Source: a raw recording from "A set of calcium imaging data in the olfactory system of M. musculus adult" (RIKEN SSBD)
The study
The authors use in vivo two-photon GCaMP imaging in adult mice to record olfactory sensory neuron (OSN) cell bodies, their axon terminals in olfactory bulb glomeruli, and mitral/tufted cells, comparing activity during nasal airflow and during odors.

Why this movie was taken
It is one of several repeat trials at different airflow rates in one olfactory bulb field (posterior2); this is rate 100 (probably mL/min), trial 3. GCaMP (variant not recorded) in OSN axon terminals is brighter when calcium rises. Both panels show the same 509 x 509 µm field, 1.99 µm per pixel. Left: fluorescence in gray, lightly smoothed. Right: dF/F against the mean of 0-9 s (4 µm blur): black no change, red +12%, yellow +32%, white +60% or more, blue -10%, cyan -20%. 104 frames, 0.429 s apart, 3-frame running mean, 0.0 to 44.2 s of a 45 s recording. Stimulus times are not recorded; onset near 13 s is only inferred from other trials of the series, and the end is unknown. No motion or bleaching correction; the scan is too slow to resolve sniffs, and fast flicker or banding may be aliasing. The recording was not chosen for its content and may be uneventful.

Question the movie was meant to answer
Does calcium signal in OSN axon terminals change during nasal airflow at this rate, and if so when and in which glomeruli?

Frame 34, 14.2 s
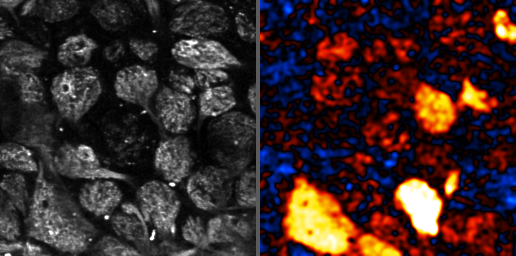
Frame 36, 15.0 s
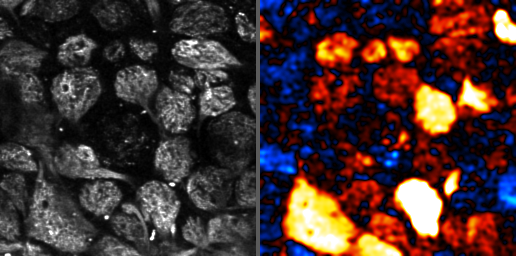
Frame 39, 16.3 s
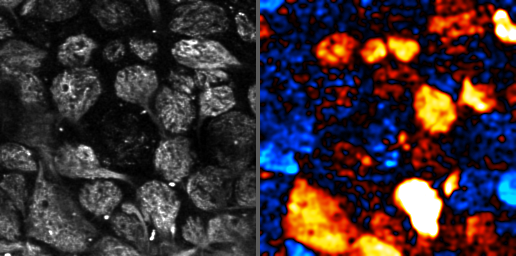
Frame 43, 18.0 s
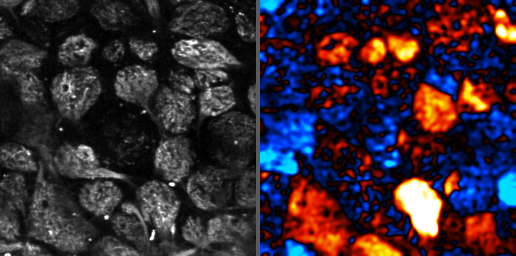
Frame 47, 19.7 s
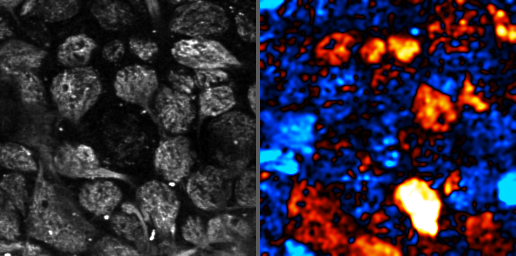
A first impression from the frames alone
One receptor channel is suppressed during the response, then ramps into a long off response. Seen: OSN terminals here dip from 14.2 s to about 16% below baseline, cross baseline near 25.3 s, fill the visible tuft by 27.0 s, peak near 31% at 30.5 s and fade only by about 42 s. The rise starts about 1 s after the tapered channel falls fastest (24.5 s) and takes about 5 s to peak, so it is a slow ramp rather than a rebound burst. The notes report the same sequence in the other trials at this rate. Known: GABA and dopamine restrain OSN boutons, and odorants can hyperpolarise some OSNs. Inference: release from presynaptic inhibition alone should return calcium to rest. A long overshoot suggests renewed OSN firing, as could follow inhibition of receptor current in the nose, late odorant arrival or changed breathing.

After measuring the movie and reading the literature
Smell input dips in airflow, then overshoots
In one living mouse, the nerve endings in one smell-processing unit dimmed while air flowed through the nose in six of six recordings, and in five of the six then became brighter than before for about 10 to 15 seconds after the flow apparently stopped.

Sensory neurons of one receptor type send their axons to a shared glomerulus, so it reads out one receptor channel. Most responding glomeruli here brighten when nasal airflow apparently begins near 13 s. One, cut by the left edge, does the reverse: it darkens by about 21%, crosses baseline at 25.3 s, reaches +43% near 30 s and is half-decayed at 38 s.

What is missing comes first. Flow duration was not varied, no stimulus or breathing trace exists, and neither cell bodies nor blockers are available. So locking to offset and mechanism are untested. The strongest counterexample is the only rate-300 movie: the glomerulus dips but only returns to baseline.

The dip is present in six of six movies and the overshoot in five. The rise is fastest 0.9-1.7 s after the strongest flow-excited glomerulus falls fastest, which places it near flow end. It takes about 3.4 s from 10 to 90%, so 'slow ramp' overstates it. Overshoot is not a general sequel of suppression: in nine other suppressed regions, none of 54 measurements exceeded +10%. Shift is at most 0.3 pixel and saturation negligible. The three-frame running mean could blur onsets by about a second, but could not create either phase; both appear in the fixed-contrast gray panel, so the dF/F display did not make them.

The baseline itself is unsettled. Relative to four stable glomeruli, this one's resting brightness ranged from 0.64 to 1.40, highest in the rate-300 movie, where its post-flow level was 1.43. It may have had little room to rise. Against that, overshoot size did not follow baseline among the other five movies (r 0.03), and a small focal change could contribute, because the fibre pattern differs between trials. Rate and baseline cannot be separated.

My preferred reading (about 55%) is suppression of basal activity during flow, then extra excitatory drive at offset. Rebound within the neurons, a change of nasal air, pressure or breathing, and unusual tonic presynaptic inhibition of this glomerulus all remain possible sources. The first reader's doubt that simple release from inhibition suffices is supported only in that other suppressed regions do not overshoot.

The likely source paper was not readable. The nearest paper opened, PMC6768483, reports mouse glomeruli whose responses are reduced during air delivery and rise with vacuum; bees show airflow inhibition and fly receptor axons show off responses. A dip followed by a 10-15 s overshoot in one mouse glomerulus is what is left, so I score it a new case of known kinds. Decisive tests are varied flow duration, interleaved rates, recorded breathing, and imaging of matching cell bodies.

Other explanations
1. Ligand build-up, pressure change or altered breathing after flow stops, as the source of the offset drive: about 30%. For: one glomerulus only, lasts 10-15 s, absent in the one rate-300 movie. Against: prompt, consistent onset (6 of 6 rises within 1.7 s of the taper's fall); does not alone explain the dip. Untested; overlaps with the best reading.
2. Presynaptic GABA/dopamine inhibition and its release as the whole account: under 10%. For: the dip lags flow-excited glomeruli by about 0.9-1.7 s. Against: 0 of 54 overshoots in other suppressed regions. Not excluded if X alone is tonically inhibited at rest.
3. Independent slow fluctuation of X's tonic level: about 3%. For: twofold baseline change between trials. Against: same timing in 5 of 5 overshoot movies.
4. Motion, focus, bleaching, saturation, display or averaging: under 3% for the within-trial sequence. The 3-frame running mean smears about 1 s, so it can soften onsets but not make a 10 s dip or a 15 s overshoot. Movies are not baseline-rescaled in the gray panel, where both phases appear. Shift at most 0.3 px. Against certainty: focus could contribute to the between-trial baseline change, since X's pattern correlation 50_2 to 300_4 is 0.65 versus 0.91 in a control glomerulus.
5. Spill from the diffuse suppressed zone: under 3%. Absolute change there is -0.013 versus -0.070 in X; the gap below X changes -0.003.

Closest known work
NEAREST OPENED: PMC6768483 (passages read), OMP-GCaMP6f OSN glomeruli in mouse. During clean-air delivery most lateral-bulb glomeruli responded below breathing amplitude; vacuum onset strongly activated a ventral subset; dorsal bulb showed only mild suppression. Same: OSN terminals, opposite signs for opposite pressure steps. Differs: widefield, breathing-linked amplitudes, vacuum steps, lateral bulb. LEFT AS NEW: a dip below pre-stimulus baseline then a 10-15 s overshoot, starting near inferred flow end, in 1 glomerulus.
PMC8691435 (passages read): honey-bee antennal lobe; clean air excites some glomeruli and inhibits others. Insect; no such overshoot in passages read.
PMC5960692 (passages read): Drosophila ORN axons show on, off and prolonged odor patterns. Insect, odor.
PMC7335155 (passages read): mouse OSN glomeruli; inhibitory odor responses easier to detect in glomeruli than cell bodies. No off overshoot in passages read.
PMC13116878 (passages read): glomerulus-specific basal activity depending on airflow; cites airflow responses in about 50% of glomeruli. No flow-offset response found.
PMC9352350 and PMC7073388 (keyword passages read): nothing matching.
PMC5676773 (abstract only): fly OSNs inhibited through constitutive receptor activity.
PMC4826873 (opened, keyword search gave no match): PI3K-mediated inhibition of mammalian ORNs.
PMC7443284 not accessible. Inagaki et al. 2020 Cell Reports seen only as a citation.

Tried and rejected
Motion, saturation and neuropil bleed: rejected for the within-trial sequence. Overshoot as a general sequel of suppression: rejected, 0 of 54 in nine other regions. Dip and overshoot in different parts of the tuft: rejected in most movies; in 50_2 only 84% of pixels show each. Flow rate 300 abolishes the overshoot: not accepted, since baseline was already high. Overshoot size set by baseline: r -0.75 over six trials but 0.03 without 300_4, so not accepted. Accumulation across trials: trial order is inferred from file names only, and 100_1 starts below 50_4, so dropped as a claim. A check failed on a missing module.

